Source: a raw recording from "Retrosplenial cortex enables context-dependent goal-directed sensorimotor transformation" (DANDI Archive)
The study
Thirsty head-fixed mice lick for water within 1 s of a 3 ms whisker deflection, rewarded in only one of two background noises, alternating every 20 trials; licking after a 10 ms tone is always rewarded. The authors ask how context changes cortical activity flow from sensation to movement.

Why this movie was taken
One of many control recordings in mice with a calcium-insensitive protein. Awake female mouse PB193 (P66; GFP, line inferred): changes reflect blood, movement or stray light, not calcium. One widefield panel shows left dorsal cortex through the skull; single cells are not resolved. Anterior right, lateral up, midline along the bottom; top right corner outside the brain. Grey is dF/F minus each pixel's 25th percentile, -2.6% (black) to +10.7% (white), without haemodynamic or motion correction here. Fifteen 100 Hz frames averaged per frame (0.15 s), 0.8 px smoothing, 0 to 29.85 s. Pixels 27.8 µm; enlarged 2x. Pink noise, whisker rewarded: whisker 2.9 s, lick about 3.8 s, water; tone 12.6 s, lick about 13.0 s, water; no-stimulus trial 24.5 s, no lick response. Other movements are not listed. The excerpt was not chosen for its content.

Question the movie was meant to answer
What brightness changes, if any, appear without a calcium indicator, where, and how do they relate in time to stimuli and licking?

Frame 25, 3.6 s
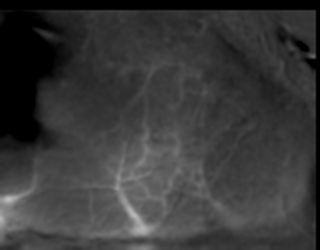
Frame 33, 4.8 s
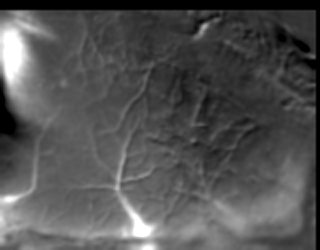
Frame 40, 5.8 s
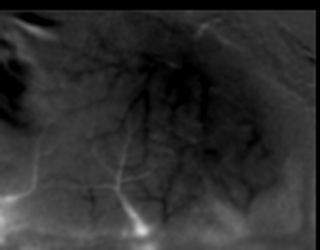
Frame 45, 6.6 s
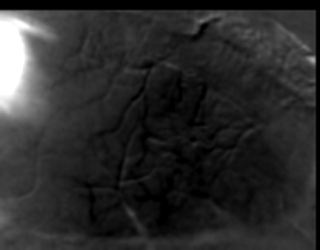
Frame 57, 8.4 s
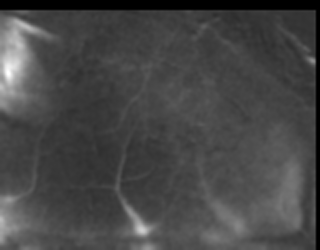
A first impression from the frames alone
A GFP brain gives a fast, structured change after both stimuli and before the detected lick. Seen in frames: within 0.3 s of the whisker deflection the posterolateral patch jumps and the brain begins to shift, with veins following from 3.15 s. After the tone, all of these change together by 12.75 s. Both precede the detected lick, and the frontal margin is included. Established: GFP does not report calcium. Inference: startle, preparation to lick or arousal moves the brain and venous blood early enough to imitate a sensory or premotor signal in an indicator mouse. The notes report a similar vein step before a lick in another recording from this mouse, and none after two whisker deflections without licks in a different GFP mouse.

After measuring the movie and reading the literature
Veins brighten before the lick without calcium sensor
In two of three mice whose brain fluorescence cannot report nerve activity, the large veins and edges of the cortex brightened between a cue and the detected lick (four of five lick trials), but the same change also came with no cue, so it is most likely a by-product of body movement.

The tests that would settle cause, raw 100 Hz frames aligned to jaw video over all GFP trials and a comparison with indicator mice that lick, could not be run here.

This mouse carries GFP, which does not report calcium, so changes must come from blood, movement or stray light. The observation holds in both trials of the movie. After the whisker deflection at 2.9 s a posterolateral patch brightens in the 3.0-3.15 s frame; the posterior vein follows at 3.15 s and the trunk vein and margins clearly by 3.45 s, before the lick near 3.8 s. After the tone at 12.6 s these places change together at 12.75 s, before the lick near 13.0 s, though the frontal change is tiny. The vein signal is a single-signed ridge, not the bright/dark pair of a sideways shift. The patch clips and shows hair-like lines; ear or fur is an inference.

Across GFP movies the step precedes the detected lick in four of five lick trials (two mice) and follows it in the fifth (a third mouse). A stricter margin-minus-centre rule leaves two or three of five, and loses the tone trial. In five no-lick trials, two with whisker deflections, none shows the step together with shift; brightness alone gives one or two. Shifted stimulus times rarely match the medial-strip count (P below 0.01), but margin minus centre gives P 0.004-0.09. The largest instance, at 19.2-19.5 s, follows no listed event. So the change is not specific to a stimulus.

Movement is the simplest account. In the source study the jaw opens about 0.1 s after the whisker stimulus, well before the listed lick, so a change between the two need not be preparation. Movement drains large midline and meningeal veins, and licking and chewing move the brain. How much is venous blood and how much shift stays open: regression removed the tone-trial trunk step but not the whisker-trial one.

It does not imitate the early sensory map: in the 0.1-0.25 s frame after the whisker neither veins nor whisker cortex rise. For later pre-lick signals at the midline and front the caution is fair; no haemodynamic or motion correction turned up in the Methods I read.

Processing: 0.15 s averaging blurs latency by up to a frame, and event times are rounded to 0.1 s, which matters for the second PB193 recording. Subtracting a percentile shifts each pixel's level but cannot create a step, and display limits distort only the patch. Without motion correction, shift contributes to texture and edges.

Nearest known is the tdTomato control of the same task family, with positive midline and frontal signals. New here is single-trial timing on named veins: a fresh case of known contamination.

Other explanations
1. Stimulus-locked startle independent of licking (about 0.15 as an extra component). For: the patch jumps 0.1-0.25 s after the whisker and 0.15-0.3 s after the tone; published sound-evoked twitches at 67-100 ms and under 50 ms. Against: no step in two PB192 whisker trials without licks, late in PB194, uncued at 19.2 s. Few trials; not excluded. 2. Pure lateral brain shift (about 0.15). For: texture rises with the step; trunk and shift mode correlate r -0.79; regressing the mode out removes the tone-trial trunk step (residual 0.0). Against: single-signed ridge; whisker-trial residual stays +3.4% trunk, +3.9% posterior vein at 3.45 s before the mode moves. 3. Evoked neurovascular response (under 0.05): too fast, wrong places. In the tone trial the auditory spot does rise 0.5% at 12.75 s (z 2.3), but less than the veins. 4. Stray light: accepted for the patch, unlikely for the vein pattern. Camera fault under 0.03. 5. Chance meeting of frequent uncued movements (about 0.1): 4-7 shift-linked onsets in this clip and 6-14 in the second PB193 recording.

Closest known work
Nearest: PMC8285666 (opened; whisker to delayed lick, widefield): tdTomato controls showed 'some positive intrinsic optical signals' in 'midline and frontal regions', smaller than in RCaMP mice, and no whisker-evoked response. Same: indicator-independent midline and frontal brightening in a lick task. What is left as new: single-trial timing against cue and lick, location on named veins, and uncued repeats. PMC11931294 (opened): fast haemoglobin fall in draining and meningeal veins at locomotion onset; same vessels and sign, but locomotion and spectroscopy; it also says early vascular responses may be startle artefacts. PMC12119086 (opened): GFP brightens about 1% at locomotion onset; no lick task. PMC13326863 and PMC9905016 (opened): sound-evoked twitches; neural recordings. PMC4181491 (abstract only): dural vessels constrict during locomotion.

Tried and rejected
Regressing out one shift template: inconclusive, shift and vein signal co-vary, and it removed the tone-trial trunk step. First event detector looked ahead two frames and its P 0.001 is superseded by the backward-looking sweep of 16 rules, which lowers the pre-lick count in margin minus centre to 2-3 of 5. PB194 no-stimulus trial at 11.8 s: medial strip alone crosses every threshold, margin minus centre crosses up to 0.8%, without a shift onset; counted as slow blood drift, but it counts against the medial strip alone. PB192 whisker trials: medial strip crosses 0.6% once, with the whole brain. PB192 tone: the medial strip was already drifting up before the step (+0.6% at 22.2 s). Searches for the abdominal-coupling brain-motion paper found no copy; known only from a reference list. Not run, for lack of data: alignment to jaw video, 100 Hz latencies, hit/miss statistics, comparison with indicator mice.

